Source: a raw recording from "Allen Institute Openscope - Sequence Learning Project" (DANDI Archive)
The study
Head-fixed mice on a running wheel passively watch three 2 s greyscale natural movie clips (A, B, C) while two-photon imaging covers four visual cortical areas at two depths each. Sessions in random order come before and after training on the fixed sequence A-B-C. The study asks whether cortical neurons come to predict a learned sequence, and whether this is common to several areas.

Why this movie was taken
It is one of many sessions, an unselected excerpt 23 min into a random-order session after three A-B-C training sessions. Awake male mouse 680787, 110 days old, Cux2-CreERT2;Camk2a-tTA;Ai93: GCaMP6f in upper-layer excitatory neurons, brighter when a cell fires. Area PM, 261 µm deep. Left: fluorescence. Right: dF/F against each pixel's median in this clip, 0 to +36%, more smoothed. Flickering speckle is noise. 142 frames, about 0.42 s apart (4 raw frames averaged), 0 to 59.26 s; 1.2 µm per pixel. Onsets (s): C 0.8, 12.8, 14.8, 20.8, 24.8, 32.9, 46.9, 52.9; B 2.8, 26.8, 30.8, 34.9, 40.9, 42.9, 56.9; A -1.2, 16.8, 28.8, 48.9, 54.9, 58.9; grey 4.8-12.8, 18.8, 22.8, 36.9-40.9, 44.9, 50.9. Running: 0 until 45 s, then 1, 1, 2, 10, 16 cm/s per 3 s. Steadily bright cells look dark at right.

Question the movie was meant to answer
Which cells brighten, when, and does their activity relate to clips, grey screen or running?

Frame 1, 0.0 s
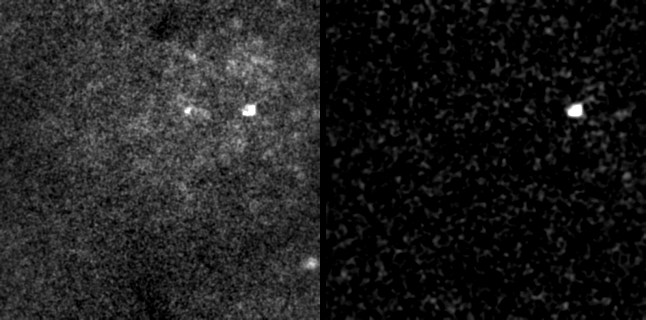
These are excitatory pyramidal neurons in upper-layer cortex of PM, a higher visual area that receives much of its input from primary visual cortex. When a neuron spikes, voltage-gated channels admit calcium, GCaMP6f binds it and the soma brightens within a fraction of a second. The signal then fades over roughly a second as calcium is cleared, so each flash is a lagging, smoothed report of a burst. In other work, upper-layer firing is sparse and is shaped by visual input, running and arousal. Here the mouse has been trained on A-B-C but now sees the clips shuffled, so a cell might follow a clip, the grey screen, movement, or a learned expectation.

At this moment the mouse is still and clip A has been on for 1.2 s. One neuron is strongly active, its soma far above its own median in dF/F, while almost all its neighbours stay near baseline. A small bright cell beside it and another at the tissue edge do not stand out in dF/F, so their calcium or resting fluorescence is probably near its usual level rather than rising. The active neuron may be responding to A, but its firing could have begun before the excerpt or be spontaneous; repeats of A will test this.

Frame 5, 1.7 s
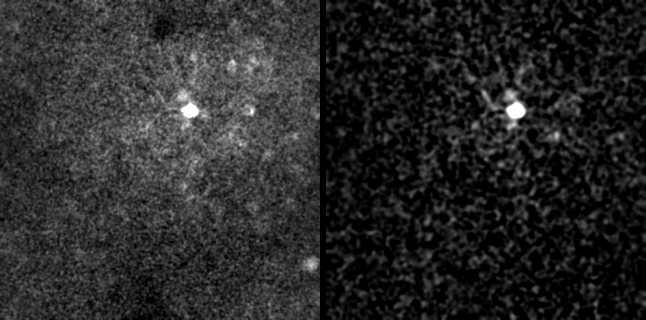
Activity passes from one neuron to another as the screen switches from A to C at 0.8 s. The first cell probably stopped bursting before the switch: it stays strong to 0.4 s, is already dimmer at 0.8 s, and falls near its median by 1.7 s as calcium is cleared and GCaMP6f releases it. Its neighbour, the small bright cell noted earlier, is still near baseline at 1.3 s, then surges within one frame, about 0.9 s into C. Thin processes radiating from its soma brighten too, probably dendrites carrying calcium from back-propagating spikes or synaptic input.

The surrounding neuropil also rises slightly from 1.3 s, which could reflect many axons and dendrites responding to C, though a small shift in tissue or light could do the same. The second cell may prefer a feature within C rather than its onset, but one trial cannot exclude spontaneous firing. The mouse is still, so running does not explain the burst.

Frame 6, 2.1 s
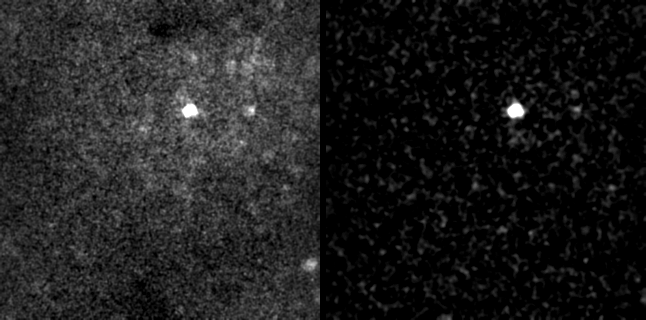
The C-period neuron still holds high calcium 1.3 s into the clip, while the signal in its thin processes has dropped back into the noise within one frame. Its soma remains far above its median, only slightly reduced in extent, so the cell has either kept firing or stopped so recently that calcium clearance and GCaMP6f unbinding have barely begun; the saturated display cannot separate these. Dendrites probably lose calcium sooner than the soma because their membrane, which carries the pumps, is large relative to their volume.

The surrounding neuropil also falls back, so its rise lasted under a second and was not sustained through C. However, processes and background dimmed together, and a slight shift in focal depth could produce that too, which weakens the earlier reading of the neuropil rise as a visual response. No other neuron clearly joins in, and the mouse remains still, so activity here is confined to essentially one cell.

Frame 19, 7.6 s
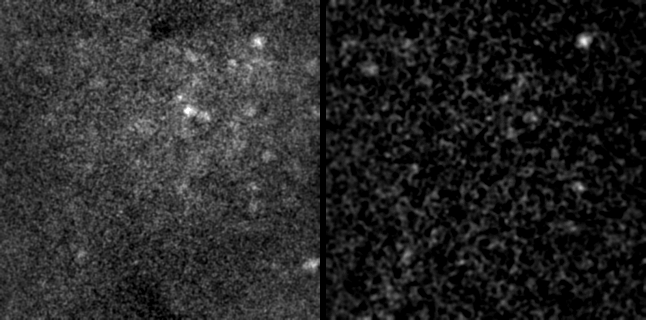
Activity moves to other neurons as C gives way to B at 2.8 s and grey at 4.8 s. The C-period neuron is well into its decline at 2.9 s and back near its median by 3.8 s, so its burst probably ended before C did; its still-bright soma is resting fluorescence. A nearby neuron is up at 2.9 s, only 0.1 s into B. Visual latency and GCaMP6f's rise time make late C, or spontaneous firing, a likelier cause than B, and it is almost gone one frame later.

At 3.4 s, 0.6 s into B, a neuron at the tissue edge is active and a close pair of spots, probably two touching somata, brightens briefly and weakly. By 3.8 s an upper-cluster neuron joins. All three could be responding to B. The edge cell is quiet by 5.0 s. The cluster neuron decays to baseline by 5.9 s, then jumps back to about its first height at 6.3 s, 1.5 s into grey, with a weaker rise in the central cell's small neighbour, and is fading at 7.6 s. This second burst needs neither a clip nor running, so it probably reflects ongoing network activity or a delayed response to grey. The broad background rises at 3.8 and 6.7–7.6 s do not track one stimulus and may include slight focus or light changes.

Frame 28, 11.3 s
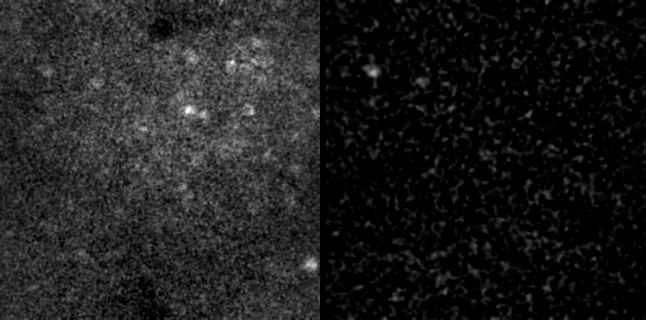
Upper-layer neurons keep firing under unchanging grey, with no clip and no running, so this activity is probably spontaneous, driven by recurrent input or internal state. As the earlier grey-period neuron fades, a neuron on the opposite side of the field, already slightly raised at 7.6 s, climbs from 8.8 s to its full height by 9.7 s and holds it to 10.9 s, far longer than one brief burst, so it probably spikes repeatedly. Its neighbour is weakly up at 9.2 s, absent at 10.1 s and strong at 10.9 s, when a distant neuron, weakly up since about 9 s, is also at its highest. They may share input, but one coincidence cannot show it.

All three drop together by 11.3 s, along with the background. The steadily bright somata hold their brightness and the tissue structure matches its usual plane as well as before, so the shared drop more probably reflects an end of common drive, followed by GCaMP6f's fast decay, than a change of focus. A small axial shift that spares those cells cannot be excluded.

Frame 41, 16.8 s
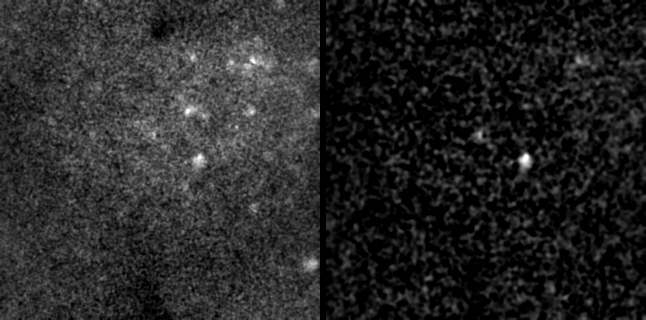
Upper-layer firing quiets as grey gives way to two successive C clips, then a neuron bursts late in the second one. The sustained grey-period neuron dips at 11.8 s, is raised again by 12.6 s, just before C, and is gone by 14.3 s. This decline looks like the end of a spontaneous episode rather than suppression by C, since similar dips occurred under grey.

At 14.3 and 16.0 s, 1.5 and 1.2 s into the repeats, no soma stands out in dF/F. The earlier C-period neuron was still strong at that phase, so a reliable C preference now looks doubtful.

A soma quiet at 16.0 s is already far above its median at 16.4 s, 1.6 s into C and before A, and is still high at 16.8 s with a weaker upper-cluster neuron. A therefore cannot have started it. It is the same soma that was up at 2.9 s, just as the first C ended, so late-C content may drive it. No such burst followed the first repeat, by 15.1 s, so any preference is unreliable and spontaneous firing remains possible. Steadily bright neighbours do not surge, which argues against focus.

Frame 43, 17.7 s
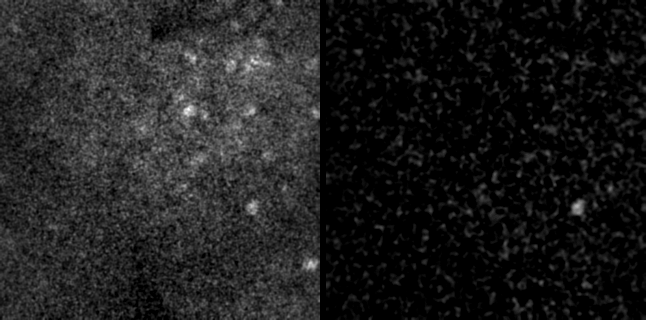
A different upper-layer neuron becomes active early in clip A, while the late-C cell loses nearly all its signal. The new cell is near its median at 16.8 s, modestly raised at 17.2 s and clearer at 17.7 s, 0.9 s into A. That timing allows a visual response and fits calcium building up over several spikes, but one trial cannot separate this from spontaneous firing. The mouse is still, so running is not the cause.

The late-C cell peaks at 16.4 s, falls by about a third by 16.8 s and is a quarter of its peak by 17.2 s. A brief burst followed by ordinary calcium clearance explains this. The first C-period cell stayed high for longer, so it probably fired a longer burst. The steadily bright somata keep their brightness and place throughout, so a change of focal plane need not be invoked for either the fall or the new cell's rise.

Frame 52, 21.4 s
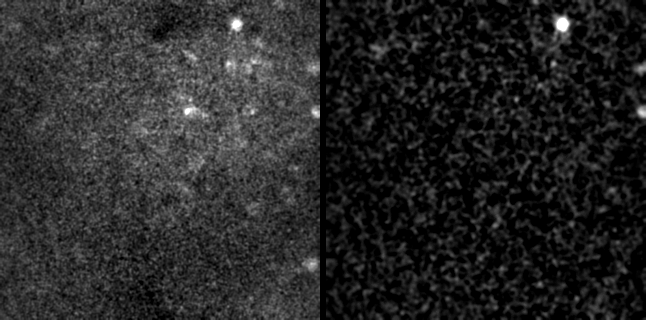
Upper-layer firing falls quiet late in A, then returns one neuron at a time through grey and into C. The A-period cell is near its median by 18.1–18.5 s, while A is still playing, so any response was brief.

No soma stands out clearly at 19.3 s. By 20.2 s an edge neuron is strongly active without a clip or running, which again suggests spontaneous firing. It peaks at 20.6 s, is still high at 21.0 s and is fading by 21.4 s.

A previously quiet neuron beside the vessel-like gap is slightly raised at 20.6 s, the last grey frame, and far above its median at 21.0 s, only 0.2 s into C, where it stays at 21.4 s. This strong burst therefore probably began in grey, and C is unlikely to have triggered it; no such burst was seen at the same phase after the earlier grey-to-C switch. A second edge cell joins by 21.4 s, when visual drive is more plausible. The background rises then too, but far less than these somata, so focus alone is unlikely.

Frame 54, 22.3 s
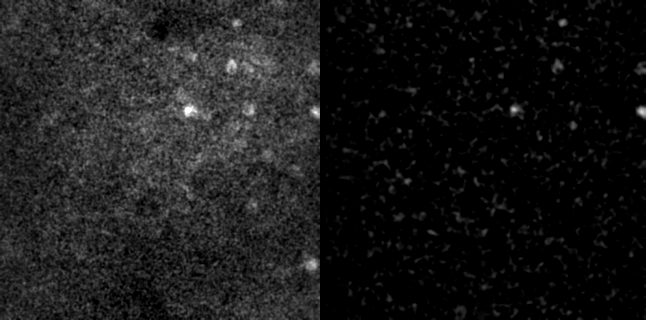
Two upper-layer neurons burst almost together about 1.1 s into C. Both are near baseline at 21.4 s and far above their medians by 21.9 s, while the edge cell stays strongly active. This delay is long enough for a visual response. The more central, steadily bright neuron is the small C-period cell noted at 1.7 s, so it has now surged at nearly the same phase of two C clips. That partly revives a C-feature preference, although its absence in the two intervening repeats means the response is unreliable at best.

The vessel-side neuron is much dimmer at 21.9 s, as the other two rise, so its burst has probably ended. By 22.3 s both newly active cells dim sharply and the background falls, while the upper cell appears as a ring around a dark centre, probably its GCaMP-poor nucleus. The other steadily bright somata do not dim with them, so both bursts were probably short and their calcium is already clearing. The edge cell is still clearly raised, which points to longer firing there. Running remains zero.

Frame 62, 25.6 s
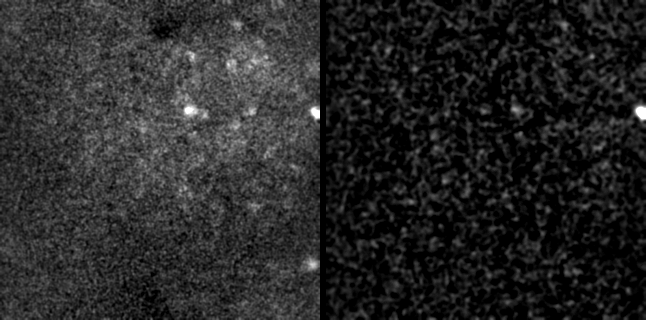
Upper-layer firing subsides as C gives way to grey, then one edge neuron bursts strongly when C returns. The central C-period cell and its upper partner are almost at baseline by 22.7 s, just before C ends, so their bursts were brief. The edge neuron fades more gradually and is near its median by 24.4 s, with no other strong soma burst during grey.

The edge neuron is moderately raised at 25.2 s, 0.4 s into C, and far above its median at 25.6 s. This timing fits visual latency plus GCaMP6f's rise. If it is the edge cell that joined by 21.4 s, it has now been active early in two consecutive C presentations. Its silence in the back-to-back repeats from 12.8 s argues against a reliable preference.

The central cell is only weakly raised, so its C preference is not yet supported again. The broad background rise could be neuropil drive or focus, but it is far smaller than the edge cell's surge. Running remains zero.

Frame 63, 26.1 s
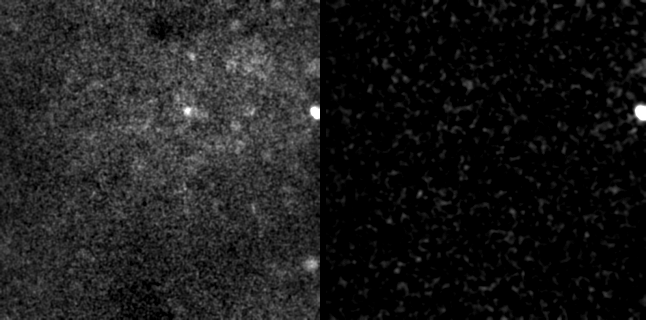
The edge neuron keeps its calcium high 1.3 s into C, while the rest of the visible upper-layer population stays near baseline. Its soma remains far above its median and looks slightly fuller, so it has probably kept firing since 25.6 s, although saturation hides whether calcium is still climbing. If this is the same edge cell as in the previous C, it was also strongly active at about this phase then, which fits a response to C's content a little better than a chance burst.

The central cell's weak rise is gone. It surged about 1 s into C in the first and fourth presentations but not in this fifth one, so its C preference weakens to two repeats in five.

The background falls across most of the field, so a small focal shift could hide a weak response, but the edge cell's undiminished signal shows that its activity is not a focus effect. Running is still zero.

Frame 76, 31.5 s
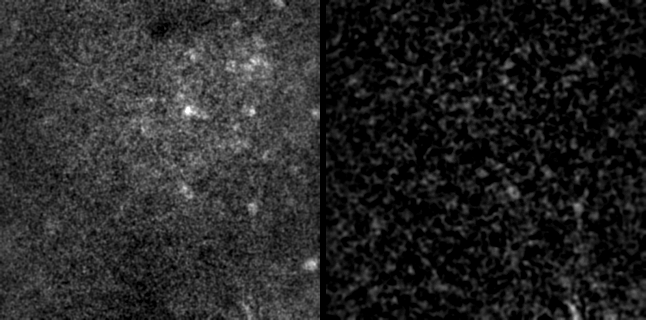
Upper-layer activity passes in turn from the edge neuron to a few cells during B and A, then falls nearly silent. The edge neuron is still strongly raised at 26.9 s, just after C ends, and has lost most of its signal by 28.2 s. The remainder lingers faintly to 29.8 s, slower than a single decay, so a few later spikes probably sustain it.

The close pair of somata that rose 0.6 s into the first B brightens again at 27.3 s, 0.5 s into this one. A neuron in the upper cluster is slightly raised then too and far above its median at 28.6 s. The lower neuron seen early in the previous A also brightens by 28.6 s, as a ring around its GCaMP-poor nucleus, and is still raised 1 s into A, when a neuron on the far side of the vessel-like gap flashes. Nearly all are at baseline by 30.7 s.

At 31.5 s, 0.7 s into the next B, the close pair is up once more, its third rise at this phase of B and the best sign so far of a response to clip content. The broad background and a process at the tissue border also brighten, which may reflect local neuropil drive. The tissue has not shifted sideways, and the mouse is not running.

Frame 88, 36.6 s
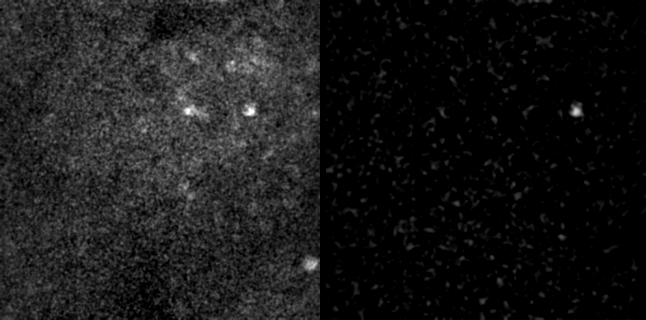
Upper-layer activity passes between neurons as shuffling happens to produce the trained order A-B-C. One upper-cluster neuron is raised at 32.4 s, late in B. Another, slightly up at 31.9 s, is far above its median at 33.2 s, 0.3 s into C. This could be anticipation of C, but its rise during B makes B drive or spontaneous firing at least as likely.

At 34.0 s, 1.1 s into C, the central C-period cell surges, stays high at 34.5 s and is only faintly raised by 34.9 s. It has now burst about 1 s into three of six C clips, which strengthens an unreliable preference for content there. Those clips followed A, grey and B, so the trained transition is not required. The edge neuron's strong signal in the previous C does not recur, weakening its preference.

At 36.1 s, 1.2 s into the next B, two responses peak together: the close pair of somata, now brighter than in any earlier B, and the central cell's neighbour, which opened the excerpt active during A and is fading here by 36.6 s. The pair has risen in all four B clips so far and in no other stimulus, so B content probably drives it. The neighbour fits no single clip. Running remains zero.

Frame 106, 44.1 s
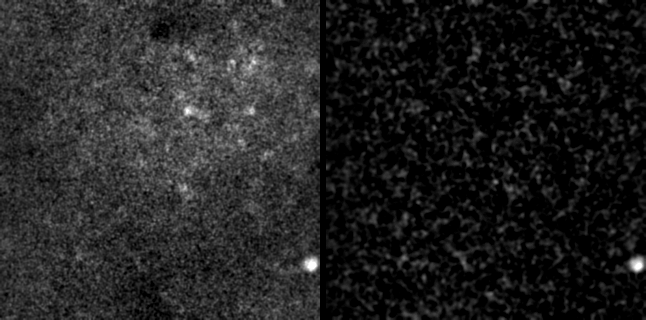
Upper-layer neurons again take turns firing through grey, then a bright edge neuron dominates the back-to-back B clips. This is the steadily bright edge cell, not the one that was strong in C. The central cell's neighbour is near baseline by 37.4 s. An upper-cluster neuron is raised at 39.1 s, then at 40.3 s the edge neuron and two others are active together, and by 40.8 s two neurons near the field's centre are strong. With no clip or running, this is probably spontaneous firing, perhaps from shared recurrent input.

The edge neuron has almost returned to baseline 0.7 s into B, when a vessel-side cell is modestly raised. It is up again as the first B ends and far above its median from 43.3 s, only 0.4 s into the second. Its grey-period burst makes spontaneous bursting as plausible as B drive.

The close pair of somata rises faintly late in the first B, at 42.5 s, and clearly at 43.3–43.7 s in the second. It has now brightened in all six B clips, once only weakly, and in no A, C or grey period, so it is the strongest clip-related response so far. The central cell's neighbour shows no rise at 42.9 s, 2.0 s into B.

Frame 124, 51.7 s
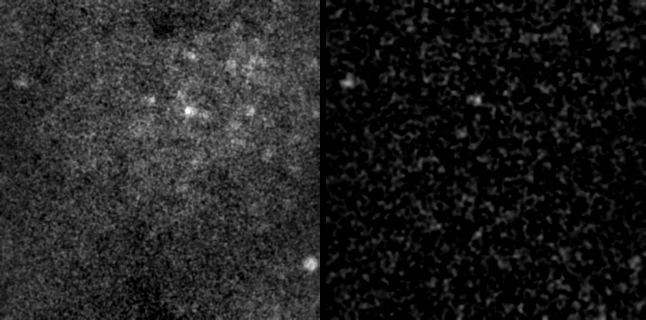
The bright edge neuron ends its long burst while other upper-layer neurons fire briefly, one at a time. Its signal is saturated in dF/F into grey, still high at 46.7 s, then falls through C and A to near its median by 51.7 s. A decline of about five seconds greatly outlasts one GCaMP6f decay, so continued, dwindling spiking probably supports it. Because the burst began before running and outlives B, neither simply explains it, and a spontaneous episode now looks likelier than a B response.

The central C-period cell does not surge at 47.9 or 48.3 s, 1.0–1.4 s into the seventh C, weakening its preference. Its small adjacent neighbour, modestly raised through grey at 45.0–46.7 s, bursts at 47.5 s, 0.6 s into C, and has faded by 47.9 s; another neuron flashes at 47.1 s, too early for C to have caused it.

Two other neurons are active 1.5 s into A and gone by 51.7 s. A previously quiet neuron then bursts strongly at 51.3 s, 0.4 s into grey, and has lost more than half its signal by 51.7 s, when a distant cell is weakly up. Late A, the offset of A or spontaneous firing could explain it. Slow walking, about 1–2 cm/s, has started without any broad increase in firing.

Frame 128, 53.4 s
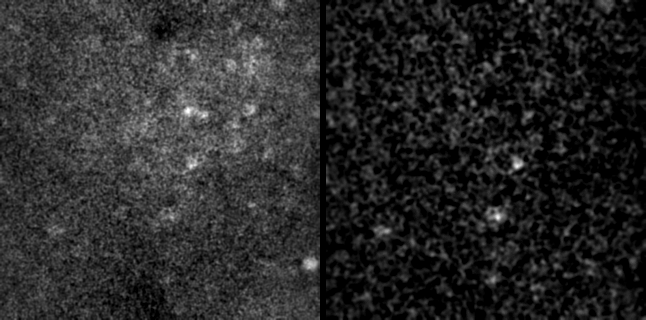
Weak upper-layer firing keeps changing hands through the grey screen, and two centrally placed neurons then become active as C begins. The pair from the previous note fades by 52.5 s, when a neuron toward the opposite side of the field, already up at 52.1 s, and another beside the steadily bright edge cell are raised. Both are lost by 53.0 s. A third neuron sits near the detection limit at 52.1 s and is weakly up at 53.0 s. Signals of one or two frames are what a few spikes would give, and brief events vanished as fast while the mouse was still, so walking need not be moving the tissue.

At 53.4 s, 0.5 s into C, the lower of the two central neurons is clearly raised; it was already faintly up at 53.0 s, too early for C to have started it. The upper one appears only now, so a visual response is possible. The central C-period cell shows no surge, but its usual phase, about 1 s into C, is still ahead. Walking at about 2 cm/s still brings no population-wide increase.

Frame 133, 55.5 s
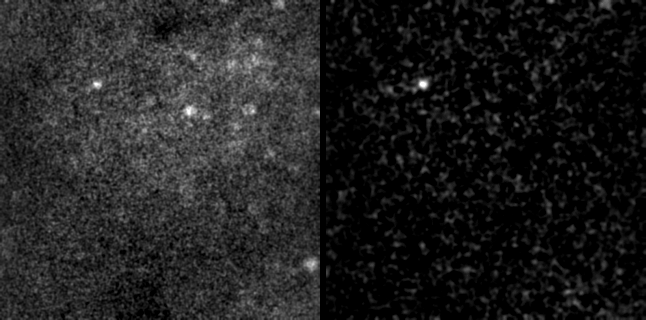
Upper-layer activity stays sparse even as the mouse speeds up to about 10 cm/s, with single neurons firing in turn rather than the population rising together. Both central neurons raised at 53.4 s are close to baseline by 53.8 s, as after brief bursts, so their possible response to C remains weak evidence.

The tissue-border neuron that fired in the first B surges at 53.8 s, 0.9 s into C, stays high to 54.6 s and is nearly gone by 55.1 s. Its timing allows a response to C, but its earlier activity in B argues against a simple preference. The central C-period cell does not surge in this eighth C, leaving it at three in eight.

The neuron that flashed as the previous C began is strong again at 54.6 s, this time 1.7 s into C, probably a short burst at no fixed phase. Another appears at 55.1 s, barely into A, and is still strong at 55.5 s. It started too early for A to be the likely trigger. It also fired in grey at 9.2–10.9 s with the mouse still, so running is not required either, and spontaneous firing is the simplest explanation.

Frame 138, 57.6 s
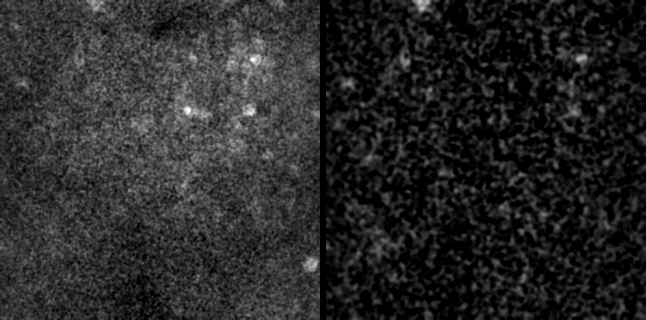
Upper-layer activity still passes among a few neurons, with no population-wide surge, as the mouse runs at 10–16 cm/s. The neuron that rose at 55.1–55.5 s is near baseline at 55.9 s; losing most of a signal within one frame is fast, but brief bursts did the same while the mouse was still.

At 55.9 s, 1.0 s into A, a neuron that also fired in grey at 40.8 s surges far above its median, so neither A nor running is needed to drive it. It is dimmer at 56.3 s, when its steadily bright neighbour, the cell active as the excerpt opened, rises. Both are low at 56.7 s and return at 57.2 s, while a cell at the tissue border is strongest when they are lost. Repeated short bursts or a small axial movement could produce this alternation; the other bright somata keep their brightness and place, which gives no support for movement.

By 57.6 s, 0.7 s into B, an upper-cluster neuron is moderately raised. A response to B is possible, but the background has also risen, so this is weak evidence.

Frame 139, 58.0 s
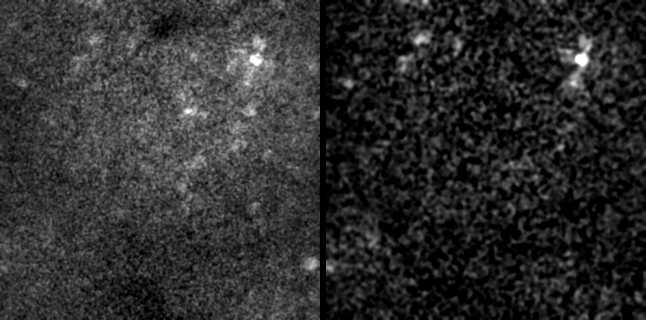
One upper-cluster neuron now bursts strongly, so the modest rise at 57.6 s, which I called weak evidence, was probably the start of a real event. It is the cluster neuron that burst late in B at 28.6 s. Its soma goes from moderately raised to far above its median in one frame, 1.1 s into B, and the processes extending from it brighten too. These are probably dendrites filling with calcium from back-propagating spikes or synaptic input, although neighbouring cells in the cluster could contribute.

The timing fits a response to B's content, but the mouse is running at about 16 cm/s, so locomotion or arousal could be driving the burst or amplifying it. The diffuse signal between somata is also at its highest of the excerpt, about 4% above its median, which could be running-related input to axons and dendrites. The tissue structure matches its usual plane slightly less well here, so a small axial shift may add to both, but it probably does not explain the size of the soma's surge. Most other somata stay near baseline, so the rise is in neuropil and a few cells rather than in the whole population.

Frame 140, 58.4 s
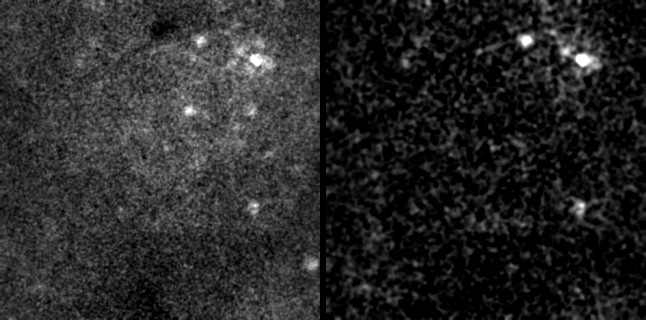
The upper-cluster neuron keeps its calcium high 1.5 s into B, and a neuron beside the vessel-like gap joins it, going from near its median to far above it in one frame. A thin process, probably a dendrite or axon, lights faintly beside this second cell. A lower neuron, the one active around two earlier starts of A, rises moderately around a dimmer centre, probably its GCaMP-poor nucleus. The strong cells could share drive from B or from running at about 16 cm/s, but this is one trial.

A neuron raised on the other side of the gap is lost in 0.4 s, which a short burst could explain, while the cluster cell's surrounding processes are replaced by different ones. The plane may therefore have moved slightly, and the brightening of processes at 58.0 s may have been partly an effect of focus rather than dendrites filling with calcium. The cluster cell's persistence supports a real burst, and most somata remain quiet despite fast running. The close pair that rose in the six earlier B clips shows no clear rise in this one.

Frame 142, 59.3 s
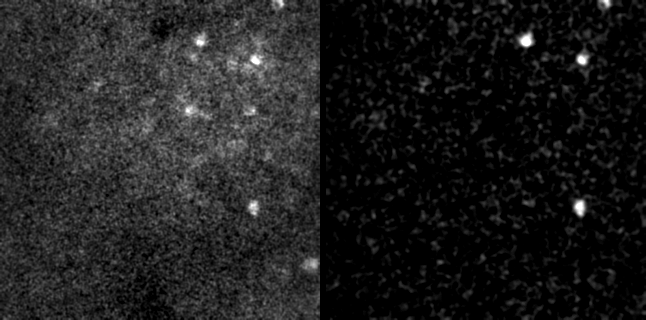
Four upper-layer neurons are now active together as B gives way to A at 58.9 s, one of the larger coincidences in the excerpt, though still a small minority of cells despite fast running. The vessel-side neuron strengthens by 58.8 s and stays high. The lower neuron climbs in each frame, which suggests continued spiking. A cell at the tissue border becomes visible by 58.8 s. All four rose before A began, so A did not start them; late B, running or shared recurrent input could have.

The cluster neuron dips and recovers within 0.4 s while its surrounding processes change, so slight axial movement may contribute. The vessel-side cell's persistence as the background falls makes movement an unlikely explanation for it.

The same cluster and lower neurons also fired around the B-to-A switch near 28.6 s, without running, which gives late-B drive some support for those two. The vessel-side neuron took no part then; the cell active at 29.8 s was a different one across the gap. Other B clips lacked this pattern. Bright somata average about three per frame in these last seconds against about one before, so fast running coincides with more active cells, but one bout under one clip cannot separate running from B.

